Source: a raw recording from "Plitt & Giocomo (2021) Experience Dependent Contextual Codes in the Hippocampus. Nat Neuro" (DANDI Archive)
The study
Head-fixed mice run virtual linear tracks whose appearance is blended between two extremes (morph 0 and 1), while hippocampal CA1 is imaged by two-photon microscopy through an implanted cannula. Groups differ in which blends they saw in training; the study asks how prior experience shapes CA1 representation of position and context.

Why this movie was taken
It is one of many sessions collected to compare groups, not chosen for what it shows. Awake male F2 (CaMKII-cre hemizygous) is a frequent-morph mouse, shown all blends equally often. Excitatory neurons in the pyramidal layer express GCaMP6f (AAV), brighter as calcium rises. Left: fluorescence. Right: same field, rise above each pixel's clip median divided by local noise; active cells are bright spots, fine speckle is noise. 140 frames, 0-44.95 s, about 0.32 s apart; five raw frames averaged, 2x2 binned, aligned, smoothed over neighbouring frames, so fast events are blurred. Bleaching uncorrected; scale not recorded. Lap 15 (morph 0.5) 2.8-31.4 s; lap 16 (morph 0) from 34.9 s to past the end. Rewards 16.7 s (326 cm), 44.9 s (276 cm). Licking 9.6-18.9, 42.4-44.9 s. Mouse nearly still about 16-22 s, otherwise moving.

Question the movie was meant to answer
Which cells in the field brighten, when, and does this relate to track position, running, reward or track appearance?

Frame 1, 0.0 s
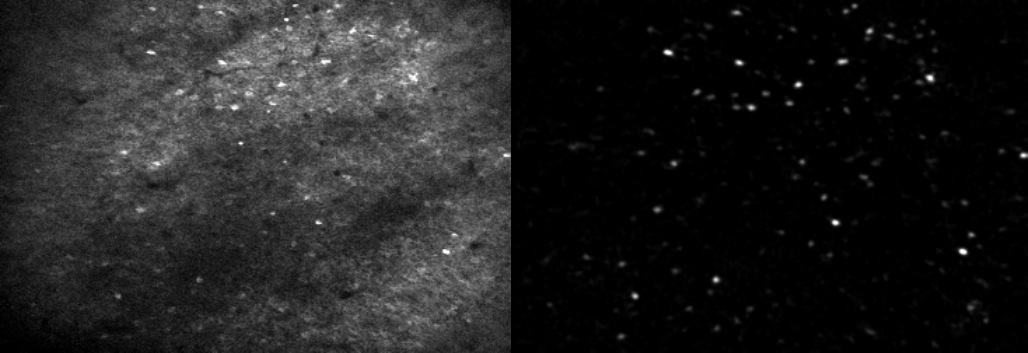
The tissue is the pyramidal layer of dorsal CA1, a sheet of closely packed excitatory neurons that receive input from CA3 and entorhinal cortex while interneurons keep most of them silent. When a pyramidal cell fires, especially in a burst, calcium enters through voltage-gated channels and GCaMP6f brightens, then fades over several hundred milliseconds, so a bright soma reports recent spiking rather than spikes themselves. In other work many of these neurons are place cells, each firing in a restricted stretch of track, and some change their firing when the surroundings change. This mouse has seen all blends equally often, so the recording can ask how its cells treat an intermediate track (morph 0.5) and then an extreme one (morph 0).

At this moment the mouse is moving between laps, before lap 15 begins, and the code is already sparse: a few dozen scattered somata stand well above their own medians while most of the layer stays near baseline. Active cells lie among silent ones, with more in the region of higher resting fluorescence, which may reflect expression or how the focal plane cuts the layer. Thin dark streaks are probably blood vessels. One frame cannot link any cell to position, running or context.

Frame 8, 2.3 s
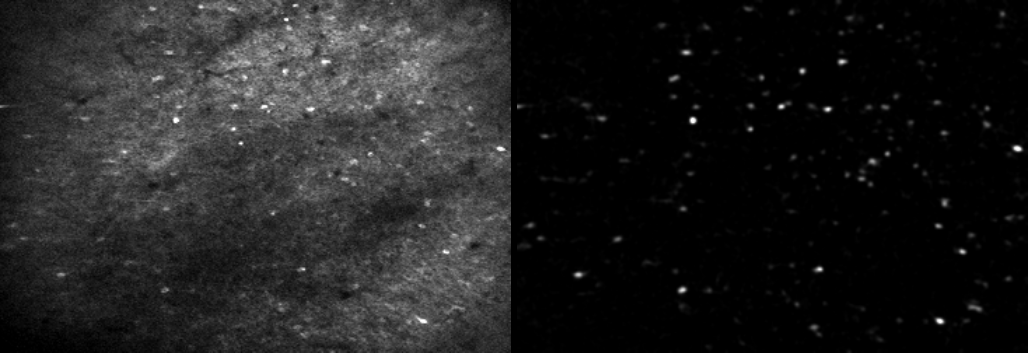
The set of active pyramidal cells turns over within about two seconds while the activity stays sparse. Several somata that were bright at the start fade over roughly a second, as expected when firing stops and calcium is pumped out, though the temporal smoothing stretches this decline. Others take over at staggered times: two neighbouring somata peak near 1.3-1.6 s and are already dimming, while another group brightens only at 1.9-2.3 s. One cell stays bright through most of the interval, so it probably kept firing longer.

Because rises and falls are staggered and intermingled, a field-wide brightness change or focus shift is an unlikely cause. The succession resembles the sequences CA1 produces during movement in other work, where cells hand over as position, distance or elapsed time changes. Here the mouse is still moving between laps, so these cells cannot yet be assigned to a place on the track; spontaneous firing remains possible until later laps show whether the same cells return.

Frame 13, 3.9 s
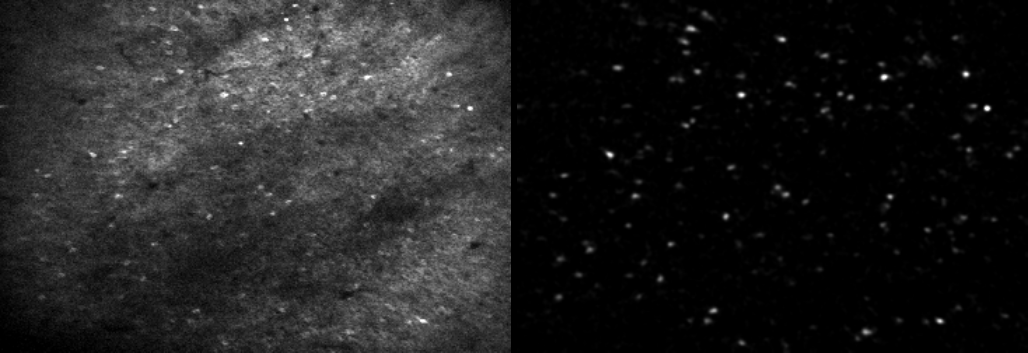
As lap 15 begins at 2.8 s, CA1 passes activity to a largely new set of pyramidal cells. Most of the somata bright at 2.3 s fade over the next second or so. Replacements arrive one after another: one cell peaks around 2.6-2.9 s and is nearly gone by 3.6 s, another turns on at 2.9 s and stays bright, and several more climb to their peak at 3.6-3.9 s. In one adjacent pair, one soma peaks first and fades while its neighbour stays up, so even touching cells follow their own timing.

The handover straddles the lap start rather than switching in one step, though smoothing blurs its exact timing. The later cells could be place cells with fields near the track entrance, or cells responding to the scene's appearance; the start of lap 16, on morph 0, will offer a comparison. One soma stays bright throughout, so its activity does not follow the lap start.

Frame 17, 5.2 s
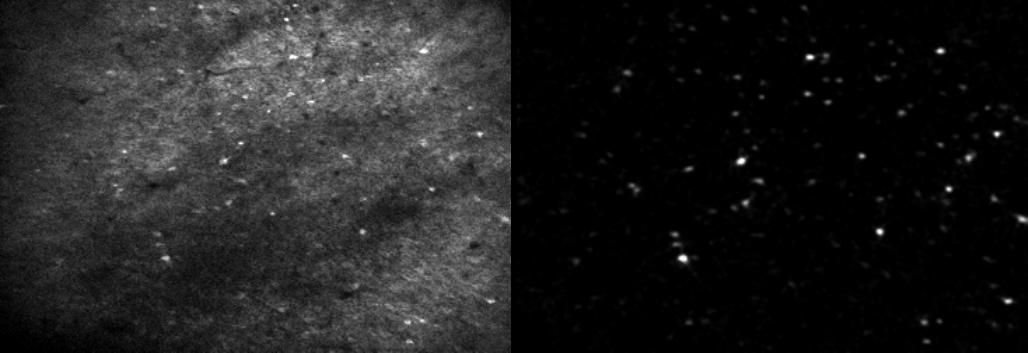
CA1 hands activity on again as the mouse moves further into lap 15. Most pyramidal cells that were bright at 3.9 s fade by 4.5 s, when few somata stand out strongly. A new set then climbs at 4.9-5.2 s, including two in the middle and lower part of the layer that go from faint to among the brightest in about 0.7 s, as expected if spike bursts load calcium faster than it is cleared. The gap is not empty: a few cells peak weakly at 4.2-4.5 s and are already fading as the strong group rises.

Somata with steadily high resting fluorescence stay in view throughout, so a focus shift is a poor explanation for the exchange. The new cells may have fields slightly farther along the track, but elapsed time or running could order them equally well, and one pass cannot separate these. Two weaker spots beside the lower bright cell rise with it, perhaps neighbouring cells firing together, or its own processes.

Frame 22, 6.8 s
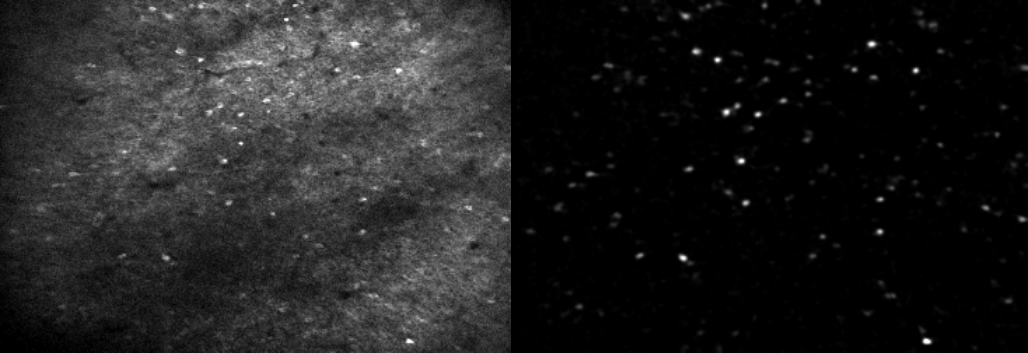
CA1 carries its sequence further into lap 15, this time as overlapping waves rather than after a lull. Several pyramidal cells active at 5.2 s fall away by about 6.1-6.5 s, while a second group, including one soma just below the brightest central cell, rises at 5.5 s, peaks near 5.8-6.1 s and is already fading. A third group then climbs, mostly in the upper layer: one cell appears at 5.8 s and stays bright from 6.1 s, and others peak around 6.5 s. The bright central cell outlasts its companions and declines slowly, probably because it kept firing rather than because calcium was cleared slowly.

Three nearby somata rise almost together, but one dims sooner, so they are probably separate cells; in other work neighbouring CA1 cells often have unrelated place fields, so their shared timing may be chance. Licking and reward come later, so neither drives this exchange. Position, elapsed time and running still remain confounded.

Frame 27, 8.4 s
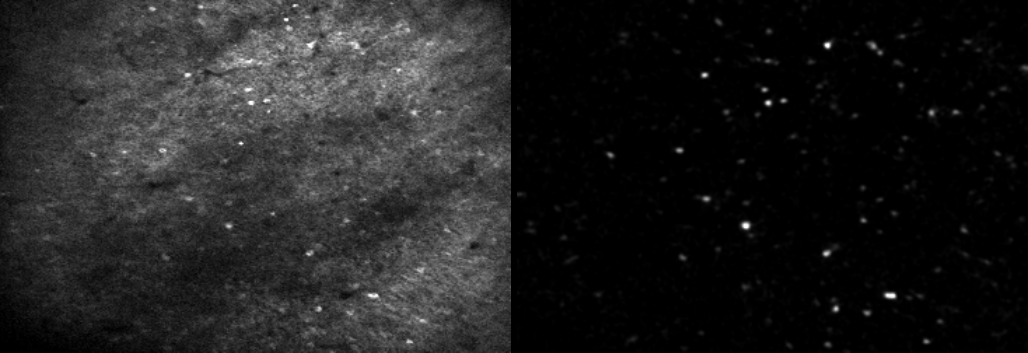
CA1 keeps handing activity along before licking begins, and the handover is visible within one small cluster. There, one pyramidal cell jumps to full brightness by 7.1 s, holds to about 7.8 s, then dims as the soma beside it rises from faint to brightest by 8.4 s; a third, just above, is still climbing. Staggered firing probably produces this order, since a shift in focus or brightness would not pass the signal from one neighbour to the next.

Elsewhere, most cells bright at 6.8 s decay gradually over about a second, as calcium is cleared after firing slows. An elongated source in the lower layer turns on by 7.4 s and stays bright, possibly two touching cells; a central soma follows by 7.8 s, and two upper cells by 8.1 s. Their longer activity may reflect wider fields or more spikes. The sequence fits successive place fields, but one pass still cannot separate position from time or running.

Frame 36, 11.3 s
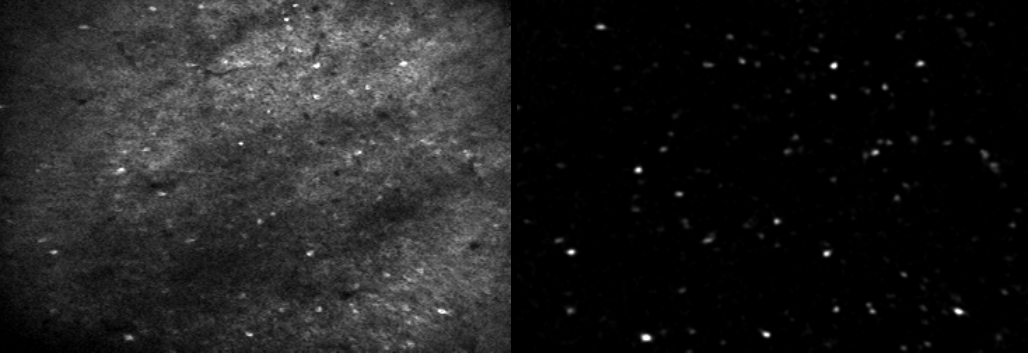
CA1 keeps its sequence going as the mouse starts licking at 9.6 s, with no synchronous burst at that moment. Most pyramidal cells bright at 8.4 s have faded by 9.1 s, although the central soma declines more slowly. A second set peaks around 9.1-9.7 s: two of these cells, and an elongated source, are already rising before licking begins, and all have largely faded by 11.0 s. A third set takes over by 10.3-11.3 s, including a soma at the lower edge that begins rising by 9.4 s.

Individual time courses differ. In one upper pair, the lower cell builds gradually from 9.1 to 11.0 s, while the upper one goes from faint to very bright between 9.7 and 11.0 s, probably reflecting different spike patterns. Another soma, bright from 9.1 s, weakens but persists.

Reward is still over five seconds away, so its delivery cannot explain these changes. Licking may reflect expectation and could influence later cells, but the staggered order fits continuing place or time coding better than a shared motor response.

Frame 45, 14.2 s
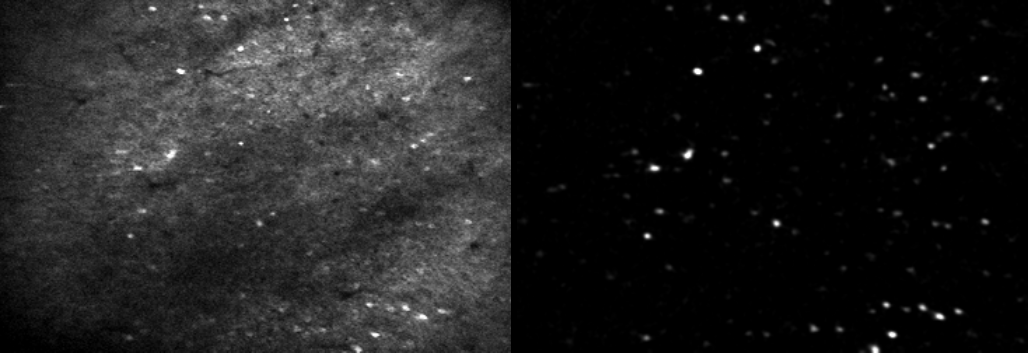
CA1 keeps passing activity between cells as the mouse licks and moves toward the reward, which is still 2.5 s away at the end of this interval. Most pyramidal cells bright at 11.3 s fade by about 12.3 s. One upper soma shows a transient's asymmetry: faint at 11.6 s, near peak at 12.3 s, then fading over nearly two seconds, as brief firing followed by slower calcium clearance would produce. A tight upper pair peaks around 12.9-13.6 s, before a later set that includes a soma faint at 13.6 s and among the brightest by 14.2 s.

In the lower layer, several neighbours stay active together from 12.3 to 13.6 s, joining one cell already bright at 11.3 s. By 14.2 s some have weakened while another soma in the row has brightened, so they are not one unit. Their overlap may be chance or shared input.

Licking continues throughout, yet the active set changes, so licking alone cannot explain it. Coding for approach to reward, position or time remains possible.

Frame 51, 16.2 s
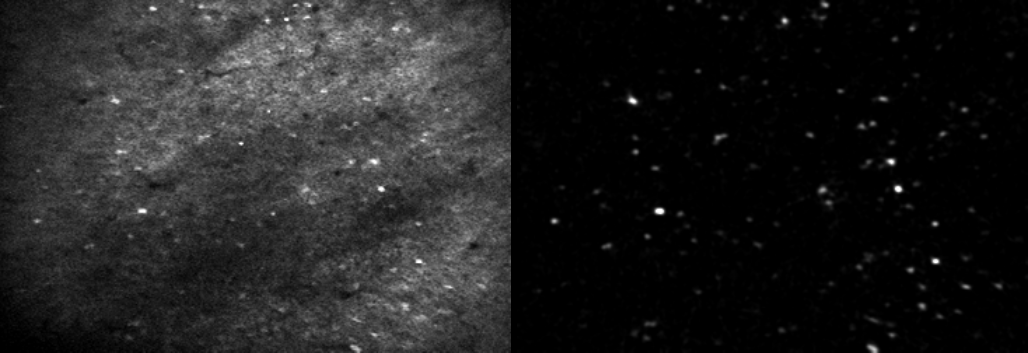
CA1 keeps exchanging active pyramidal cells as the mouse nears its stop at about 16 s, all before the reward at 16.7 s. Most of the lower row and the tight pair in the left middle of the layer, bright at 14.2 s, fade by about 15.5 s. A nearby soma climbs to near full brightness by 14.6-14.9 s and stays there to 16.2 s, so it probably keeps firing rather than decaying from one burst. Another peaks around 14.9-15.2 s and is weak by 15.8 s.

A last group rises from about 15.5 s: one upper-left soma, one just below a cell that is starting to dim, and a lower-right cell whose neighbour peaked earlier. These cells cannot be responding to reward delivery; they may mark position near the reward zone, slowing or expectation.

At 16.2 s a diffuse, irregular patch brightens in the middle of the layer, unlike a compact soma. It may be processes or an out-of-focus cell.

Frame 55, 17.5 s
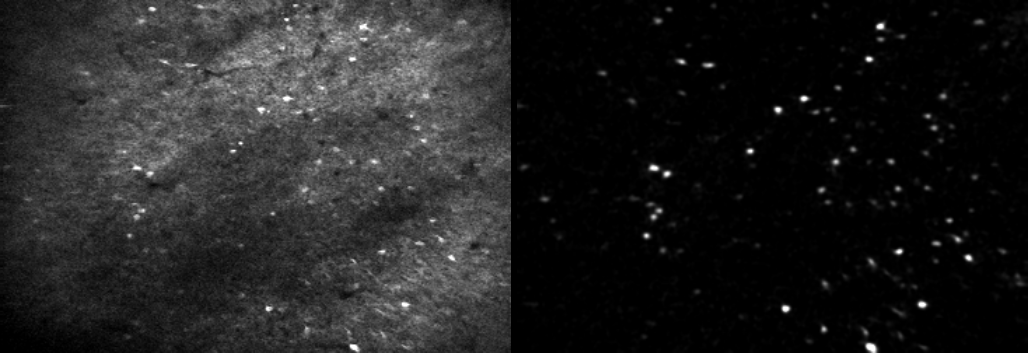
CA1 switches on a new group of pyramidal cells around reward delivery at 16.7 s, while the mouse is nearly still and licking. The cells bright at 16.2 s mostly weaken, including the upper-left soma and the long-active one at mid-left. At 16.8 s a close pair on the left and two elongated upper sources emerge together, strengthening by 17.1 s. Scattered somata in the upper and lower layer follow at 17.1-17.5 s.

This recruitment is more clustered in time than much of the earlier sequence, and with position almost fixed, a changing place is a weak explanation. Reward response, elapsed time or a shift to the resting state could drive it. In other work, sharp-wave ripples occur in such pauses and co-activate CA1 cells, but this imaging cannot detect them. One cell below the mid-left soma was already climbing at 16.5 s, so not everything follows reward.

The diffuse patch noted at 16.2 s sharpens into compact spots by 16.5-16.8 s, so it probably included somata, before fading.

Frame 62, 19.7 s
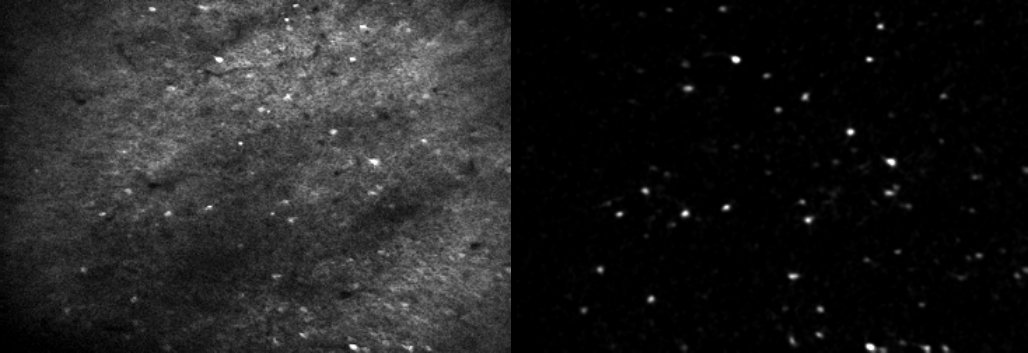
CA1 lets its reward-period group fall silent, then recruits a different set of pyramidal cells while the mouse remains nearly still. The left pair, the elongated upper sources and most companions dim steadily from 17.5 s and are faint by 18.8 s, as expected when firing stops and calcium is cleared. At that lull few somata stand out strongly, though one at the lower edge stays bright throughout. A few central cells dip and partly recover, so slight tissue motion may exaggerate the lull.

The new group starts as licking ends at 18.9 s: an upper soma and one at mid-left are clear by 19.1 s and stronger by 19.4 s, followed by a neighbour to the left and several others by 19.7 s. Such staggering looks less like one shared pulse. With position almost fixed, place alone cannot explain this exchange; elapsed time, the end of licking or rest-state activity, possibly ripple-related, could.

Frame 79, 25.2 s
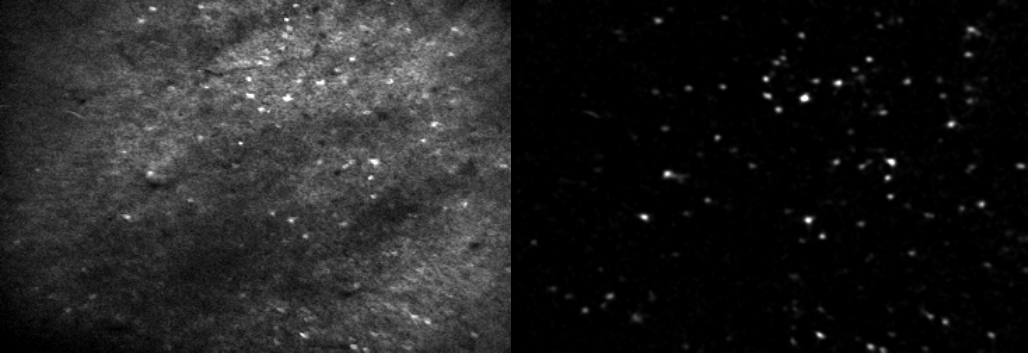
CA1 thins out while the mouse stays still at 326 cm, then recruits a much larger set of pyramidal cells as it moves off. From about 20 s the active set changes little: a lower-left soma is brightest around 20.7 s and a right-central one near 21.7 s, but several cells stay bright for two seconds or more and fade together. Over two seconds the active pattern now stays far more alike (correlation 0.6-0.8) than during running (mostly 0.1-0.45), so the handover slows when the animal stops, as expected if position or movement drives it rather than a free-running clock. About a dozen cells remain at 22.6-23.9 s. Somata with high resting fluorescence stay visible, so loss of focus is unlikely.

The recorded position is unchanged until 24 s, with a mean speed of only 1 cm/s at 22-24 s. A few cells rise in this stillness, at 23.0-23.6 s; then the count climbs from about 12 at 23.9 s to about 40 at 25.2 s as the mouse starts to creep forward. The recruitment therefore coincides with movement onset, within the two-second resolution of the speed record. About a quarter of the strong cells had also lit around reward at 16.8-17.8 s, including one of the left pair, although there is now no reward or licking. They may signal this place, or the change between stopping and moving; in other work some CA1 place cells keep encoding location during immobility and fire more at state transitions (PMC13400744).

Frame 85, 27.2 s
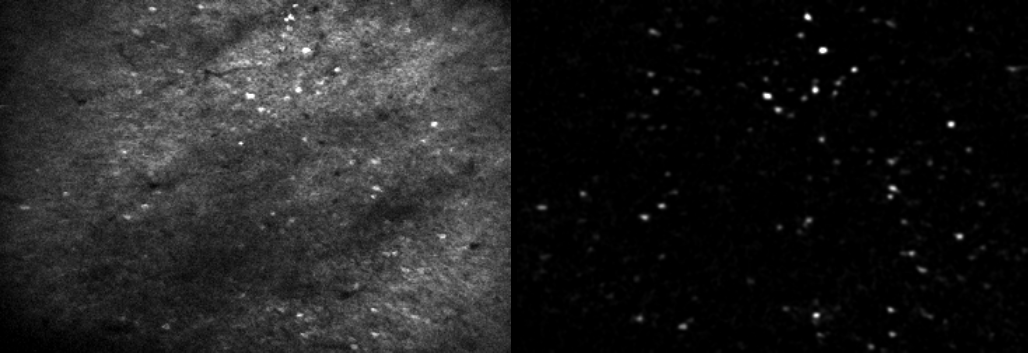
CA1 turns the large movement-onset group back into a staggered sequence as the mouse picks up speed beyond the reward site. Most pyramidal cells bright at 25.2 s, including the brightest central soma, fade over one to two seconds. In the upper layer, one soma rises by 25.5 s and peaks around 25.9-26.2 s; another emerges at 26.2 s and holds full strength from 26.5 s; a third becomes bright only at 26.8 s. In the right-central column, the upper somata dim while a new source brightens beside the lowest. One upper soma stays active throughout, probably with a longer firing period. A right-hand soma grows thin extensions that converge on it as it brightens from 25.2 to 25.9 s, probably its own dendrites filling with calcium during strong firing.

There is no licking here and reward is long past, so neither drives this exchange. The mouse covers only about 15 cm in these two seconds, so successive place fields would have to be closely packed; rising speed or time since movement began could also order the cells.

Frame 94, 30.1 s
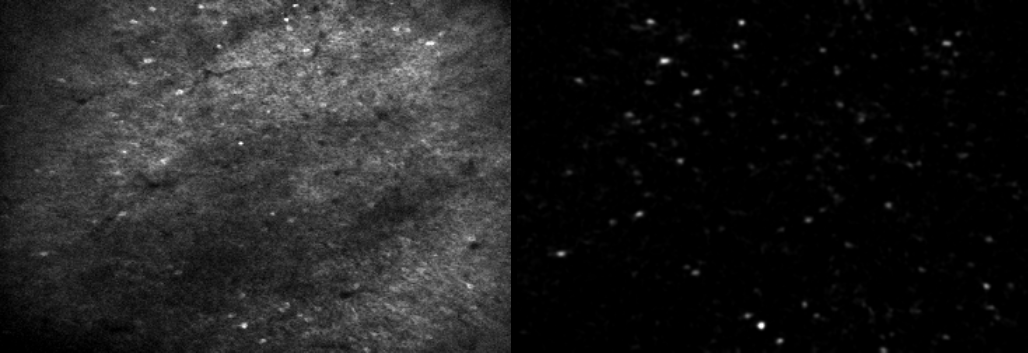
CA1 carries its sequence toward the end of lap 15, then thins to a few strongly active pyramidal cells. The upper central group fades, with a soma that was at full strength by 27.2 s dimming last, near 29.8 s. A left-upper soma and a central one are bright by 27.8 s and stay so through 29.1 s, whereas a third, faint at 28.5 s, is bright at 29.1 s and already weak at 29.8 s. The brief cell probably fired one burst, and the longer-lasting pair kept firing.

In the lower right, one soma peaks near 27.5-28.1 s before another takes over at 28.5-29.4 s. At the lower edge, a small cluster fades as two cells nearby light up, one outlasting the other. By 30.1 s new somata appear at upper left and far left.

With no licking or reward here, successive place fields remain plausible. The thinning begins while the mouse runs at about 33 cm/s, so it is not caused by stopping; it may reflect fewer fields near the track's end, but one lap cannot tell.

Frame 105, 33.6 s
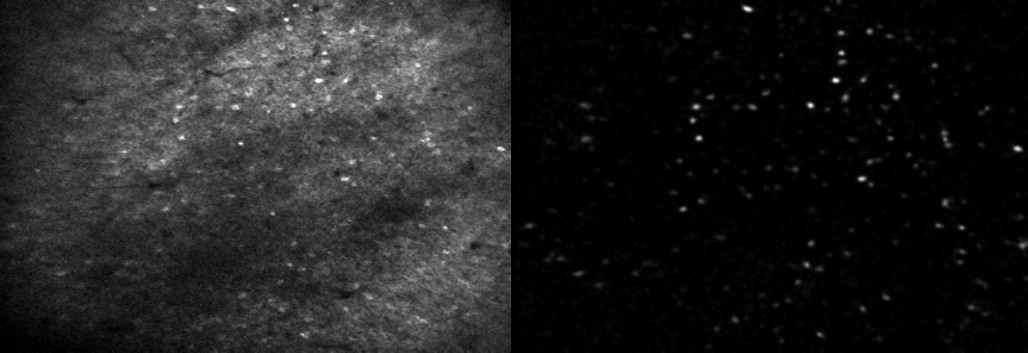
CA1 keeps its succession going across the end of lap 15 at 31.4 s and into the gap before lap 16, and here it begins to replay the sequence seen in the previous gap. After a lull at 30.7 s, a far-left pyramidal cell fades as others take over. One upper central soma, just detectable at 30.7 s, is bright at 31.4-31.7 s and gone by 33.0 s, so its rise began before the lap ended. Two central somata go from faint or moderate at 31.7 s to very bright at 32.3 s, then fade over more than a second, consistent with brief bursts followed by calcium clearance. Others follow at 33.0-33.6 s, including a cell at upper right that keeps brightening and a short column of somata at centre-left.

Many of these cells are not new. From about 32 s the active pattern matches that of 0-2 s, before lap 15, with a correlation of 0.6-0.7 and in the same order, whereas it has almost nothing in common with the running stretches between. Purely spontaneous firing is therefore a poor explanation. Something that repeats from gap to gap must order these cells: the between-lap scene, distance run or time since the lap ended, which the similar speeds in the two gaps cannot separate.

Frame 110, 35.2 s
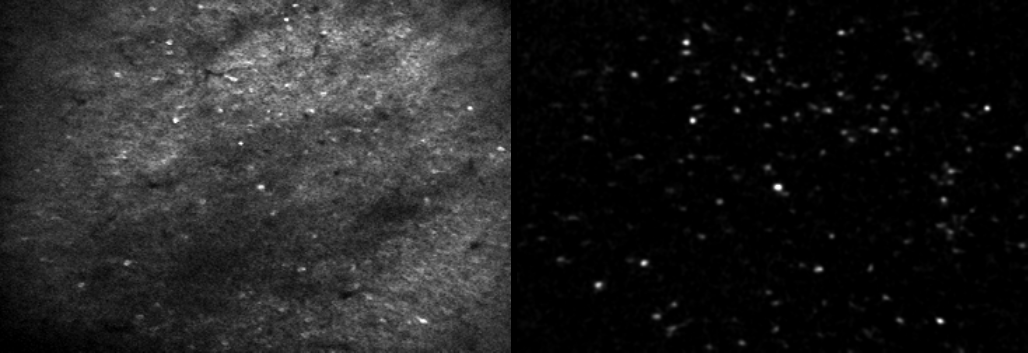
CA1 hands over to another set of pyramidal cells before lap 16 begins at 34.9 s, so entry into the morph 0 lap did not trigger most of this exchange. A central soma, faint at 34.0 s, is bright by 34.3 s and stays among the strongest to 35.2 s, so it probably keeps firing across the lap boundary. A right-central cell also rises by 34.3 s but is already fading at 34.9 s, more like a brief burst. In the centre-left column, the middle soma brightens as the one below it falls silent, so these neighbours fire independently.

An upper-left pair emerges from 34.3 s, followed by lower-left and lower-right cells that strengthen by 34.9 s. Meanwhile, the upper somata bright at 33.6 s decay over about a second.

This handover largely repeats the one at the start of lap 15: the middle soma of the column, the long-active central cell, one of the upper-left pair and several others were also active at 2.3-3.6 s, and the whole pattern at 34.6-34.9 s matches that of 2.9 s with a correlation of about 0.7. The cells therefore follow a recurring approach to the track, by place, distance or time, and the boundary set is much the same whether the coming track is morph 0.5 or morph 0.

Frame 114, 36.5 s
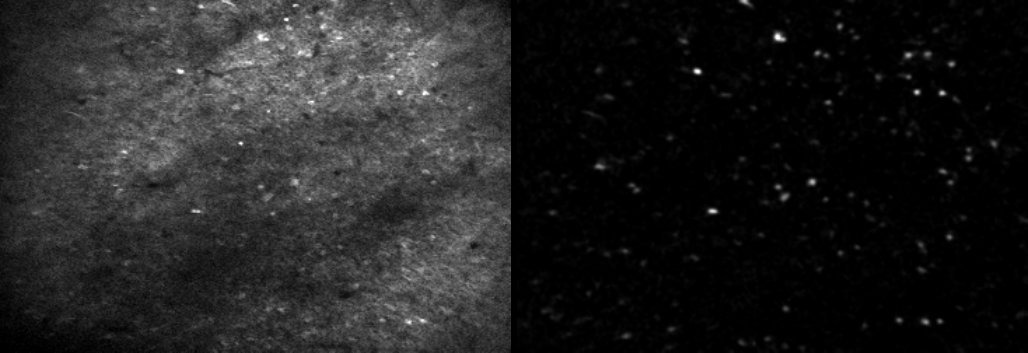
CA1 replaces its active set again in the first 1.6 s of lap 16, cell by cell rather than as a single response to the morph 0 track. The upper-left pair and the lower-left pyramidal cells fade, and the central soma that spanned the lap start weakens from 35.9 s, so its firing has probably slowed or stopped. As it dims, the soma touching it and another to its right strengthen.

Elsewhere, a right-central cell peaks at 35.6-35.9 s and is nearly gone by 36.5 s, as a brief burst would produce. An upper central soma appears at 35.9 s and stays very bright, while an upper-left and a mid-left cell climb to their brightest at 36.2-36.5 s. Of two neighbours at upper right, one is bright by 36.2 s and the other only by 36.5 s.

Part of this set is shared with lap 15: the active pattern resembles that of the same first stretch of track at 3.2-4.5 s, with a correlation of about 0.5, and of the strong cells in these two seconds about three in ten were also strong there, against one or none at other times. Early-track place fields common to both appearances fit the shared cells. The rest, including the bright upper central soma, may respond to morph 0 scenery or simply fire unreliably from lap to lap.

